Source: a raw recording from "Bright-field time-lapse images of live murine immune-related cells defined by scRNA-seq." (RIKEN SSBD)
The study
The depositors filmed single live mouse cells in bright field, then isolated each with an automated cell picker and assigned its type by single-cell RNA sequencing. One set covers three cell lines (T cell, leukemia, hematopoietic progenitor), apparently imaged as a mixture (inferred from the file name); the other covers primary blood CD4+ T, CD8+ T and B cells.

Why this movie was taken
It is one of many single-cell recordings that pair a cell's label-free appearance with its sequenced type; it was not chosen for any event. This cell was assigned to the T cell line. No treatment or control is recorded; medium, temperature and substrate are unknown. Greyscale transmitted light, one focal plane, Nikon Ti2-E inverted microscope, 20x objective. There is no reporter: brightness is optical contrast and depends on focus. 30 frames, 1 min apart, 0 to 29 min, none dropped or averaged. The field is a 32 x 32 µm crop, enlarged 4x to 400 x 400 px (0.08 µm per pixel; original sampling 0.32 µm), with fixed contrast. The crop appears re-centred on the cell in each frame (inferred), so travel across the dish cannot be read.

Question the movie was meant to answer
What do the outline, surface and internal texture of a live cell of this type look like in bright field, and do they change over 29 minutes?

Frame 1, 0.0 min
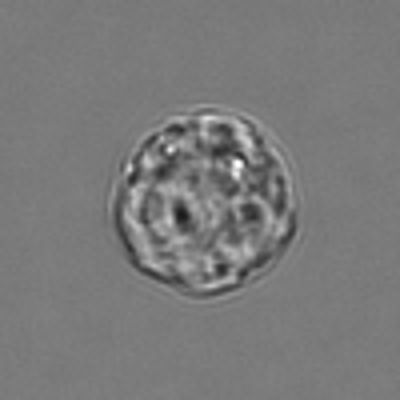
The subject is a single living cell from a T cell line, a proliferating lymphoid cell whose type was later assigned by sequencing. Such cells carry a large nucleus, often with prominent nucleoli, inside a cytoplasm of mitochondria, vesicles and lipid droplets. Beneath the membrane, an actomyosin cortex pulls against internal pressure. When the two balance and nothing adheres, the cell stays round; when cortical tension becomes uneven, it can bleb, ruffle or polarise to crawl. The recording asks how stable this surface and interior are over 29 minutes, using only refractive contrast.

At the start the cell is rounded and unpolarised, about 14–15 µm across, with no leading edge or uropod. That suggests a fairly evenly tensioned cortex and little spreading, although the slightly scalloped margin probably reflects shallow folds or low bulges of the surface. The membrane looks continuous and the interior richly structured, which argues against lysis but cannot prove health. A smoother central region is probably the nucleus, and the dense dark body within it may be a nucleolus. Small, highly refractile granules toward one side could be lipid droplets or vesicles, and a ring-bordered body near the opposite flank from the dark spot could be a vacuole or a nuclear lobe; one focal plane cannot decide.

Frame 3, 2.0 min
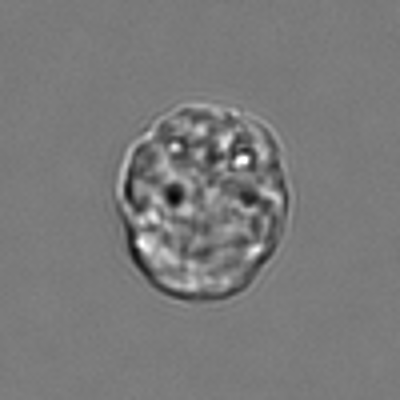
The cell is remodelling its surface without committing to a direction. Over two minutes its nearly circular outline becomes slightly taller and narrower, about 15.5 by 13.5 µm, and shallow indentations on both flanks and near the granule-rich pole now separate broad, low lobes. Cortical actomyosin is probably pulling unevenly, so the membrane bulges where the cortex is weaker and dips where it contracts; a rounded cell tilting or rolling slightly could add to the shape change. There is no uropod or leading edge, and the margin remains continuous.

Inside, the two main refractile granules keep their spacing, so the contents are not simply being scrambled. The two dark bodies shift together by about 1.5 µm toward them, as two nucleoli in one shifting nucleus might, although out-of-focus droplets remain possible. The earlier ring has lost its closed form while its dark core persists, making a vacuole or nuclear lobe less convincing.

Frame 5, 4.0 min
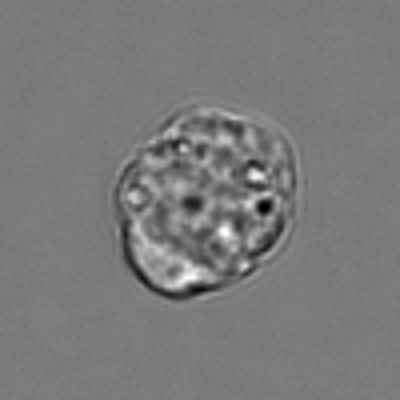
The T cell has probably enlarged one broad pole into a lobe, strengthening a mild oval it had already shown at 1–2 min. Opposite the granules, a wide convex pole already stood between shallow notches at 3 min; within a minute it becomes smoother, protrudes farther and shifts partway round, forming a lobe about 9 µm wide and 3 µm deep. The cell is now about a sixth longer than wide. The lobe is pale and largely free of granules, as expected if cytosol fills a region where the cortex has weakened or separated from the membrane while organelles lag behind. A pseudopod, or the cell tilting a clear region into view, could look similar, and this side was already pale-rimmed before, so contrast alone does not show a bleb. One lobe at one moment does not establish polarity.

The contents also turn partway around, by perhaps 15° in the same sense as the lobe: the granule and dark body on one flank move away from the granule-rich pole, while a ringed vesicle on the other flank moves toward it. Some of the lobe's new position is therefore turning. The flank's dark body sharpens within about 2 µm of the margin as its central partner fades, so tilt probably contributes. That weakens my earlier two-nucleoli reading; the flank body may be a cytoplasmic granule or droplet.

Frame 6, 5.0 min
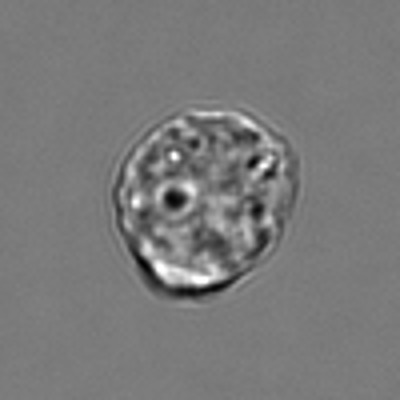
The T cell keeps its lobe out while granular cytoplasm apparently moves into it. The outline stays about a sixth longer than wide along the same axis, and the pole protrudes at least as far as a minute ago. What shrinks is the pale zone, from about 3 µm to a crescent 1–1.5 µm deep, as the notches beside it smooth and the lobe blends into a broad oval end. In other cells a bleb expands for 10–30 s, then actin reassembles beneath its membrane and the new cortex is retracted over 1–2 min (PMC4632591). A late bleb refilling with organelles would fit, and so would a stable broad protrusion; a small tilt could also exchange clear cytoplasm for granular. A narrow, granule-free rim along the flank holding the dark body may be a new shallow bulge.

The interior supports some tilt or change in depth: the central dark body shifts about 1.6 µm away from that flank and sharpens within a bright ring, while the flank's body fades and the opposite vesicle loses its ring. Such a compact, strongly refracting body could be a droplet or vacuole as readily as a nucleolus, so my initial nucleolus reading is now less secure.

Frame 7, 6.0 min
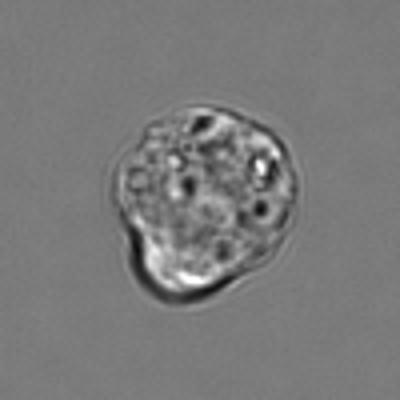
The T cell now bounds the same pole more sharply, so this sector has protruded for three frames in a row. The lobe is about 9 µm wide and 4 µm deep, chiefly because the neighbouring flank dips into a concave notch, with a shallower one on the far side; the cell's overall elongation, about a fifth longer than wide, rises only slightly. Probably the cortex there remains weak, and contraction beside it presses cytoplasm into the lobe. It holds faint texture as well as its pale rim, so it is less clearly an empty bleb. Its persistence on one side makes a broad pseudopod or early polarisation a real competitor, although no uropod has formed.

The pale rim on the dark-body flank is gone, so any bulge there was brief, while the opposite shoulder has become finely scalloped. Inside, the central body shrinks and loses its bright ring as the flank body sharpens. This reciprocal change supports tilt or focus shift, and a ring that fades this easily may be mostly optical.

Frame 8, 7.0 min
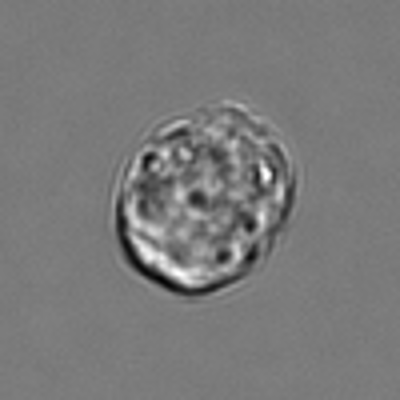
The T cell has broadened its lobe sideways while remaining elongated. The deep notch on the neighbouring flank has filled out, and the pole is now a broad arc with a pale crescent about 1.5–2 µm deep reaching onto that flank. A thin dark line partly separates this clear rim from the granular interior. It could be old cortex left beneath a displaced membrane, which would favour a bleb, but a fold or refraction at the edge could look the same.

The lobe's spread leaves the cell about a fifth longer than wide, along the same axis as before. The elongation is therefore not just the sharp lobe, and mild, lasting asymmetry remains possible, though no uropod is seen. Low, notched bulges have also appeared around the opposite pole, so cortical tension is probably fluctuating elsewhere as well.

Inside, the central dark body and the one below the brightest granule shift about 1–1.5 µm toward the lobe, while that granule moves less. Other bodies appear or vanish near the margin, so cytoplasmic flow, rolling and focus change cannot be separated.

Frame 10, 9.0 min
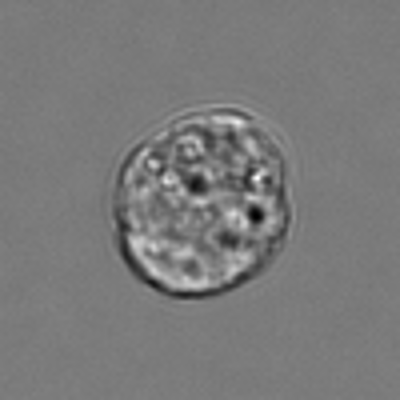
The T cell smooths its surface while keeping much of its oval form, so local relief changes faster than overall shape. A minute ago the lobe's pole had flattened into two facets meeting at a blunt corner, while the low bulges at the granule-rich pole had merged into one broader shoulder. Now both poles are smooth arcs, with a small notch left on one flank, and the cell is still about a sixth longer than wide, down from a fifth.

Beyond that notch, the formerly clear rim has become a paler, textured cap about 4 µm deep. Cytoplasm and small organelles have probably mixed back into the space, as expected late in a bleb's life, though rolling could show the same. The dark line I considered as old cortex has not persisted, so that reading is weaker.

Inside, the central dark body moves about 1.8 µm toward one flank and then about 2 µm back and toward the granules. It and the opposite flank body are now both dark and still about 5 µm apart, so they no longer alternate in sharpness; neither can be named.

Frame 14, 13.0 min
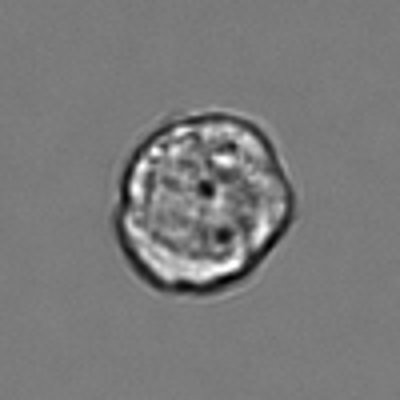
The T cell keeps returning to the same protruding pole, which suggests a lasting asymmetry as well as passing weak patches of cortex. At 10 min the former lobe's pole protruded beside a concave stretch of margin, and at 11 min it was a broader clear crescent reaching up the neighbouring flank to a notch; both times the cell was about a fifth longer than wide along its earlier axis. By 12 min the step had smoothed and the cell was nearly round. Now a blunt, pale corner appears on the opposite flank, while a slight oval remains.

The two dark bodies begin to draw together. Their separation, about 5–7 µm until 12 min, falls to about 4 µm as the flank body moves inward by 2 µm, and the bright granule near that flank moves inward too. Rolling, or cytoplasmic flow into the new corner's far side, could do this. A textured region about 8 µm wide, set off by the pale crescent, may be the nucleus. The central dark body persists throughout, regaining its ring at 11–12 min and then losing it. The margin's uniform darkening probably reflects focus or cell height, so the rim's clarity alone is not evidence of blebbing.

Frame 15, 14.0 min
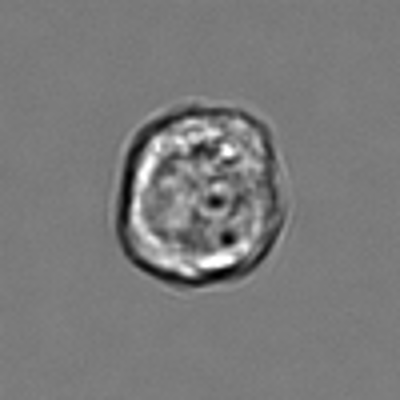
The T cell has drawn in most of the blunt corner it raised a minute ago, so this bulge on the dark-body flank was brief, unlike the recurrent lobe at the other pole. That flank is now nearly straight and the cell is about 13.5 by 14.5 µm; only a small pointed step remains toward the former lobe's pole. Cortical actomyosin has probably tightened there, although rolling could also hide a bulge. Below the step, a grey rim 1–1.5 µm wide lies outside the pale arc bordering the interior, perhaps a residual bleb or membrane fold. The notch on the opposite flank has smoothed.

The contents do not move as one flat sheet. The central dark body, ringed again, moves about 1.3 µm away from the bright granule, widening their gap from roughly 3 to 4 µm, while its gap to the flank's dark body narrows. Rotation in depth or cytoplasmic flow would fit. The pale crescent now continues up the opposite flank beside smoother material, possibly nucleus, but its edge remains unresolved.

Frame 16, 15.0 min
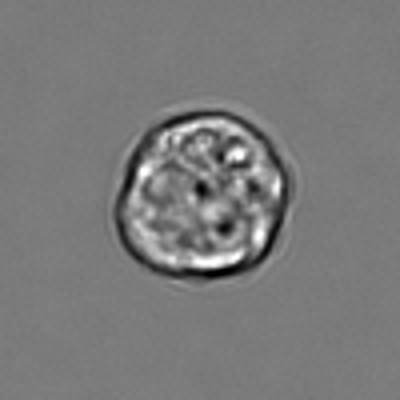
The T cell is evening out its surface again. The pointed step on the flank bearing the dark body has merged into one smooth convex margin, and the cell is now about 13.5 µm across both ways. The grey rim outside the pale arc has disappeared, with bright patches now lying directly beneath the margin. Retraction of a small bleb, or a membrane fold flattening as cortical tension evens out, would both fit. The opposite flank dips slightly as its pale crescent breaks up, so the balance is incomplete, but no front or uropod has formed.

The contents rearrange more than the outline. The bright granule moves less than 1 µm, while the central dark body seems to move about 1.5 µm away from the smoothed flank. However, the ring and pale neighbour it had a minute ago now accompany the lower dark body. Either the two have changed depth, or the ringed body itself moved about 2 µm toward the former lobe's pole. Continuous tracking of these bodies, assumed in earlier notes, is therefore less secure. Pale streaks now separate the granule-rich cytoplasm from smoother material, possibly a nuclear edge.

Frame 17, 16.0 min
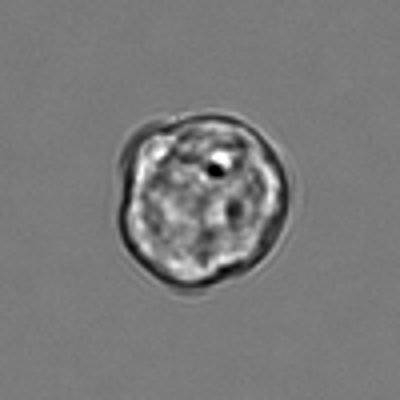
The T cell raises shallow relief in at least two places while its overall outline stays almost circular. A low grey bulge, about 1–1.5 µm deep, has appeared outside the pale arc at the shoulder between the granule-rich pole and the flank opposite the dark bodies. A similar grey rim returns on the dark-body side near the former lobe's pole, ending at a fresh notch. Both are probably shallow blebs or membrane folds over locally slack cortex, though parts of the surface at another height could look alike. The cell is only about 5% longer than wide, as a minute ago, so the evening-out of its overall form has lasted even though the margin is not smooth.

Inside, the two dark bodies appear to shift together by 1.5–2 µm toward the granule-rich pole, while the bright granule moves about 1.2 µm inward, so one dark body now abuts it. Rolling in depth or cytoplasmic flow would fit. Alternatively, the dark spot already beside the granule intensified while the central body faded. The possible nuclear edge is lost, leaving that reading unsupported.

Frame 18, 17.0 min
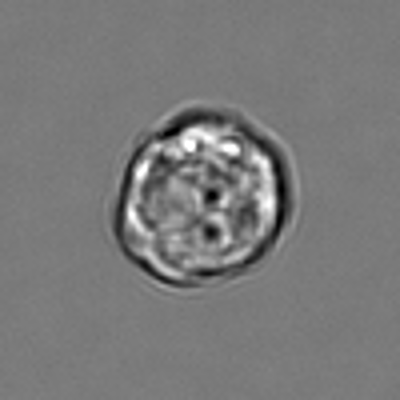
The T cell has shifted its shallow surface relief around the margin without clearly turning its contents. The grey bulge on the shoulder is gone, and a similar cap, 1–1.5 µm deep, now covers the granule-rich pole, while a new pale bulge at the former lobe's pole lies toward the flank opposite the dark bodies. Both changes share one rotational sense and would need a turn of 30–45°. The brightest granule, however, keeps its bearing around the cell, and the dark bodies move straight away from that pole. Separate low blebs or folds flattening and forming, or contraction passing round the cortex, therefore fit at least as well as rotation; tilt could add to either. With these changes the cell becomes slightly oval again.

The two dark bodies move 2–2.5 µm back from the granule-rich pole, staying about 3 µm apart, while the brightest granule moves about 1 µm outward. The granule and its neighbour are thus separable, and their contact at 16 min was probably overlap in depth. A smoother region beside the dark bodies may be nucleus, but its boundary is still incomplete.

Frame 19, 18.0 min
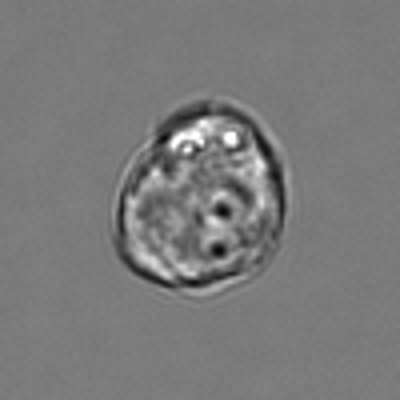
The T cell stretches back into the oblique oval it held for much of the first 11 min, now egg-shaped, narrowing toward the granule-rich pole while the opposite end stays broad. It is again about a fifth longer than wide, and lengthens along the granule axis from about 14.5 to 15.3 µm as the flank opposite the dark bodies flattens just below this pole. Uneven cortical contraction could squeeze the cell this way, though a slightly elongated cell tilting would look similar. The return to nearly the same axis suggests that some asymmetry outlasted the rounder minutes. The grey cap on the granule-rich pole persists, so this protrusion is not purely a one-minute event. The bulge and notch at the former lobe's pole have smoothed, and a thin pale sliver now lies outside the dark margin there, either a new shallow bleb or an edge effect. No uropod or leading edge is evident.

Inside, the two dark bodies move together about 1.5 µm farther from the granules and stay about 3 µm apart, while the brightest granule moves slightly outward. The pair may share one compartment or depth, separate from the granules. Their bright surroundings have also changed, so a shift in depth probably contributes; the nuclear edge remains unresolved.

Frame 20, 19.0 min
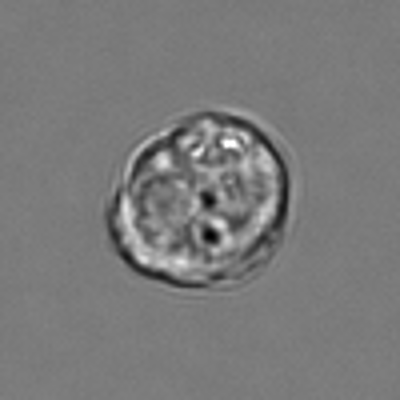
The T cell stays as oval as a minute ago, but its long axis swings by about 20° toward the flank opposite the dark bodies. It therefore shortens along the granule axis from about 15 to 14 µm and widens to just over 14 µm, as the grey cap over the granules thins. The tapered tip is lost; the elongation, about a fifth, is not. A notch now indents the flank opposite the dark bodies, with a low bulge about 1 µm deep below it, and a layered grey rim widens on the dark-body side near the former lobe's pole. Contraction has probably shifted around the cortex, though a small turn or tilt would also swing the axis and move its relief.

Inside, the dark bodies move together by about 1.4 µm, inward and toward the granules, staying about 3 µm apart, while the brightest granule barely moves, so the contents do not simply turn with the outline. The bright ring now surrounds the lower body instead of the upper, supporting a depth change. A rounded, textured region about 5–6 µm wide emerges beside them, possibly a nuclear lobe; if so, the bodies sit outside it in this plane, further weakening the nucleolus reading.

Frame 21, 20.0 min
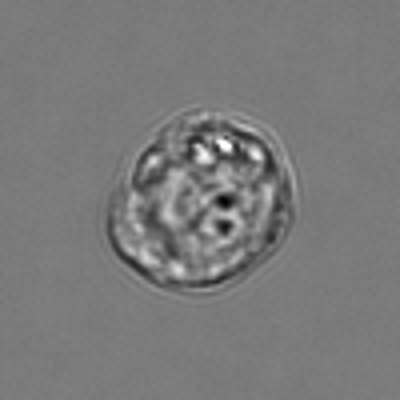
The T cell redistributes its shallow surface relief while holding its oval, about 16 by 13.5 µm on the same axis as a minute ago. The layered rim near the former lobe's pole has smoothed, and a similar grey rim now lies farther up the dark-body flank, while a pale-edged cap about 1–1.5 µm deep rises outside the granule-rich pole. The notch on the opposite flank becomes shallower. The steady axis argues against a large in-plane turn carrying this relief along. Local cortical slackening, giving a low bleb or fold, probably contributes to the cap.

The dark bodies both move about 1.3 µm toward their flank, and their separation narrows from about 3 to 2 µm, continuing an approach from more than 5 µm at 12 min. This weakens the idea that they share one rigid compartment, although tilt could foreshorten their spacing. The two brightest granules also crowd together, from about 3 to 2 µm apart. The rounded textured region has broken into streaks, so my possible nuclear lobe at 19 min is not supported. A third bright granule beside the others probably entered focus.

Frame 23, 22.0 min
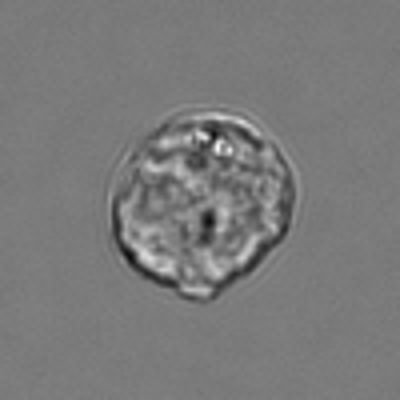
The T cell has probably pushed a small bleb through its cortex at the former lobe's pole. A broad, pale swelling there at 21 min becomes, by 22 min, a sharply bounded bulge about 3 µm wide and 1 µm deep, with the dark margin stepping outward at both sides. The straightened, evenly dark margin beside it fits a taut cortex squeezing cytosol through one weak spot, though a membrane fold or a rolling cell could look alike. Its narrow base and abrupt edges make this a stronger bleb candidate than the earlier shallow rims. At the granule-rich pole the irregular cap has smoothed into a pale crescent.

The two dark bodies move about 2 µm away from their flank and toward the bleb, mostly in the first minute, and now nearly merge, about 1.5 µm apart. Tilt could bring them into line, or cytoplasmic flow could draw them together. The third bright granule has faded, as expected if it left the focal plane, while no nuclear edge can be followed.

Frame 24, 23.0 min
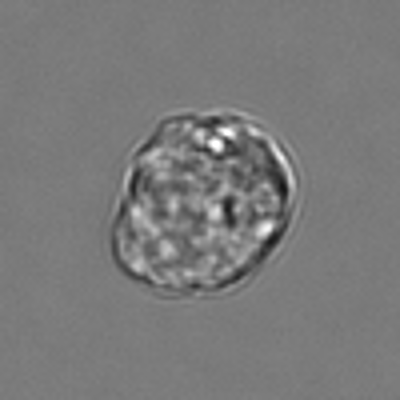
The T cell has probably lost its small bleb, while a broader lobe protrudes nearby, within the sector that has bulged most often. The sharp bulge at the former lobe's pole is replaced by a smooth arc, and beside it a lobe about 6–7 µm wide protrudes 1–1.5 µm behind a clear notch, stretching the cell obliquely to about 16 by 13.5 µm. The small bleb's disappearance within a minute fits retraction: in cytotoxic T cells made to bleb by Arp3 depletion, blebs about 3 µm across expanded in roughly 19 s and retracted in 32 s (PMC7028084). The new lobe already holds granular cytoplasm, so a shallow pseudopod or a late, organelle-filled bleb are both possible. A second low shoulder rises beside the granules.

Rolling could contribute: the pale crescent slides around the margin from the granule-rich pole in the same rotational sense as a shift from bleb to lobe. But the dark bodies move about 2 µm away from the lobe, against that turn, so a simple in-plane rotation does not explain it. They now join into one elongated body, about 2.5 µm long, the end of an approach from over 5 µm apart. Fusion, close packing or overlap in depth would look alike, and their bright neighbour switching sides favours some depth change.

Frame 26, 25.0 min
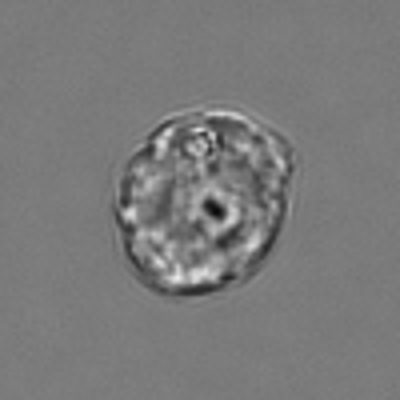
The T cell has withdrawn or turned away its broad lobe and raised a smaller bulge elsewhere, yet it remains oval. At 24 min the lobe beside the former pole had gone, and a blunt, granule-filled point stood at that pole next to a concave margin. By 25 min this pole is a smooth, dark arc, but the cell is still about a fifth longer than wide, along nearly the same axis. A grey, wedge-shaped cap 1–1.5 µm deep now sits on the shoulder beside the granules, outside a bright inner arc. It is probably a low bleb or membrane fold over slack cortex.

The lobe's change of place and the granules' shift of about 1.5 µm in the first minute share one rotational sense, so turning probably contributed, though by unequal amounts.

The bright granules have become a ringed body about 2 µm wide, while the dark pair is now one compact, ringed spot. A change of depth probably contributes to both, so the granules, my steadiest landmark, cannot be followed one by one.

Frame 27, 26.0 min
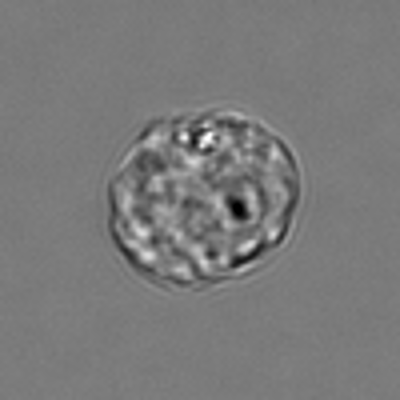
The T cell has lost the wedge-shaped cap beside the granules, another surface distortion that did not last. That shoulder is now a smooth arc, while the cell shortens along the granule axis from about 14.8 to 13.9 µm and widens from about 14 to 15 µm. Cortical contraction probably drew in the low bleb or flattened the fold, although tilt could also hide it and change the proportions. A small notch now interrupts the margin between the former lobe's pole and the flank below the lost cap. Beside it, a pale sliver lies outside a thick dark line, perhaps a shallow bleb or fold over the cortex, or an edge effect.

The ringed body resolves again into two bright granules about 1.7 µm apart, so its ring at 25 min was probably the defocused pair rather than a separate vesicle. They move little, while the dark body shifts about 2 µm toward that flank, as depth rotation or cytoplasmic flow could produce. A faint arc beside it may be an organelle edge or a diffraction ring.

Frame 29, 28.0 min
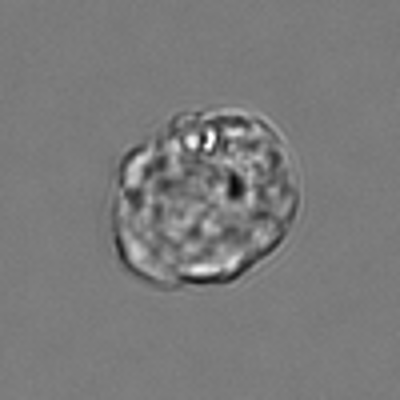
The T cell first rounds up, then becomes unevenly lobed again, so its cortex is still shifting tension near the end of the recording. At 27 min it is about 14 by 14.5 µm, and the pale sliver and notch near the former lobe's pole have merged into one thick, smooth margin. That fits a small bleb or fold being drawn in, though an edge effect is still possible. A blunt corner remains beside the granules.

By 28 min a concave dip separates a pale lobe on the adjacent flank from a small grey bulge, about 2 µm wide, directly over the granules. The former sliver's margin has flattened too. Local contraction probably pressed cytosol out on both sides of the dip, although rolling could bring existing relief into profile.

The dark body moves steadily toward the granules, closing the gap from about 6 to 4.5 µm. The granule pair crowds together and then separates, while a ringed body visible at 27 min disappears. Depth rotation probably contributes, but cytoplasmic flow remains possible.

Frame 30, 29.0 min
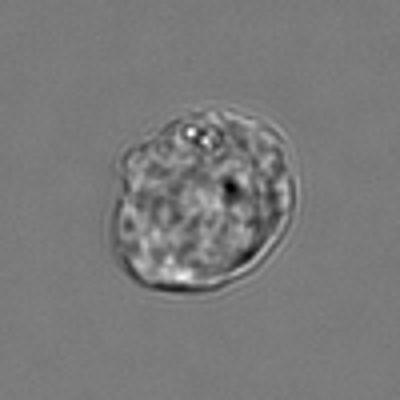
The T cell ends the recording still oval, about a fifth longer than wide, while slack probably moves to another stretch of cortex. The dip beside the granules has filled to a nearly straight margin, and the small grey bulge over them has merged into the shoulder. Between the former lobe's pole and the flank nearer the dark body, the flattened margin becomes a convex arc. A pale rim under 1 µm wide now separates its outer edge from a dark inner band lying close to the earlier margin. Membrane lifting off cortex left behind would fit, as in a shallow bleb; an edge effect at a new depth could look similar.

The dark body barely moves and one granule shifts about 0.7 µm outward, so large in-plane rotation is unlikely this minute. The fine texture still changes, leaving tilt or flow possible.

Over 29 minutes, the cell repeatedly reshaped its surface, yet its mild oval kept returning to nearly one axis, with the former lobe's pole as one end. Two dark bodies that began about 6 µm apart ended as one. It showed no sustained uropod or crawling front, and its continuous margin gives no sign of lysis, but bright field cannot identify its nucleus or organelles securely.

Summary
This rounded T cell line cell keeps its shape through a balance between an actomyosin cortex and internal pressure. Over 29 minutes its surface changes every minute, yet the cell stays mildly oval, typically a sixth to a fifth longer than wide, along nearly one axis. One end of that axis is the pole that first bulges. There a broad, granule-poor lobe stands out by 4 min, stays out at 5–7 min while it refills and broadens, and returns at 10–11 min. The cell is nearly round at 0, 12, 15–16 and 27 min, and oval again after each. Lower bulges and grey rims come and go elsewhere (13–20 min). A sharp bulge about 3 µm wide, the best bleb candidate, appears at 22 min and is gone at 23 min, when a broader lobe stands nearby. Weak cortex bulging and then being pulled in, as known from other cells, probably explains the brief changes. The lasting axis needs something steadier, such as a stable cortical asymmetry, weak attachment or early polarity. No frame shows actin, myosin or pressure. Inside, two dark bodies draw together and end as one.

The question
The movie answers partly. This cell is round to mildly oval, 13.5–16.5 µm across, with a continuous margin that is scalloped, notched or smooth by turns (0, 7, 16, 22 and 29 min). Its interior is coarsely textured, with a few highly refractile granules and compact dark bodies. Surface relief and texture change within single minutes, while projected area varies by only about 2% and the long axis persists. A dark outer and pale inner edge favours one side in nearly every frame, so pale rims are partly optical. The movie does not separate true remodelling from rolling or focus change, and the nucleus and organelles remain unidentified. One cell cannot show what is typical: three other cells of this line, filmed the same way, held no comparable steady axis.

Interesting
1. The oval's axis varies by only about 13° (standard deviation) over 29 min, although brief relief is largely unrelated from one minute to the next. The granules stay in one half of the cell, away from the lobe's pole. Weak polarity or a fixed contact with the dish could hold the axis. I am fairly sure the axis is real, unsure of its cause. Imaging the contact area, together with centrosome and F-actin labels, would test it.

2. The two dark bodies lie about 5–7 µm apart until 12 min, 3–4 µm at 13–19 min and 1–2 µm at 20–23 min, then appear as one larger body. The bright granules also gather, from several micrometres apart to a pair under 2 µm apart. Transport toward a shared site such as the centrosome, fusion of vacuoles or droplets, or slow tilt could do this. Confidence is moderate in the approach, low in fusion. Z-stacks with lysosome, lipid, centrosome and DNA dyes would decide.

3. The bulge at 22 min matches the size of blebs measured in cytotoxic T cells made to bleb by Arp3 depletion, which expand in about 19 s and retract in 32 s (PMC7028084). If blebs here are as fast, one frame a minute misses most of each cycle. Confidence in blebbing is moderate. Imaging every few seconds with membrane and F-actin labels, with and without myosin inhibition, would test it.

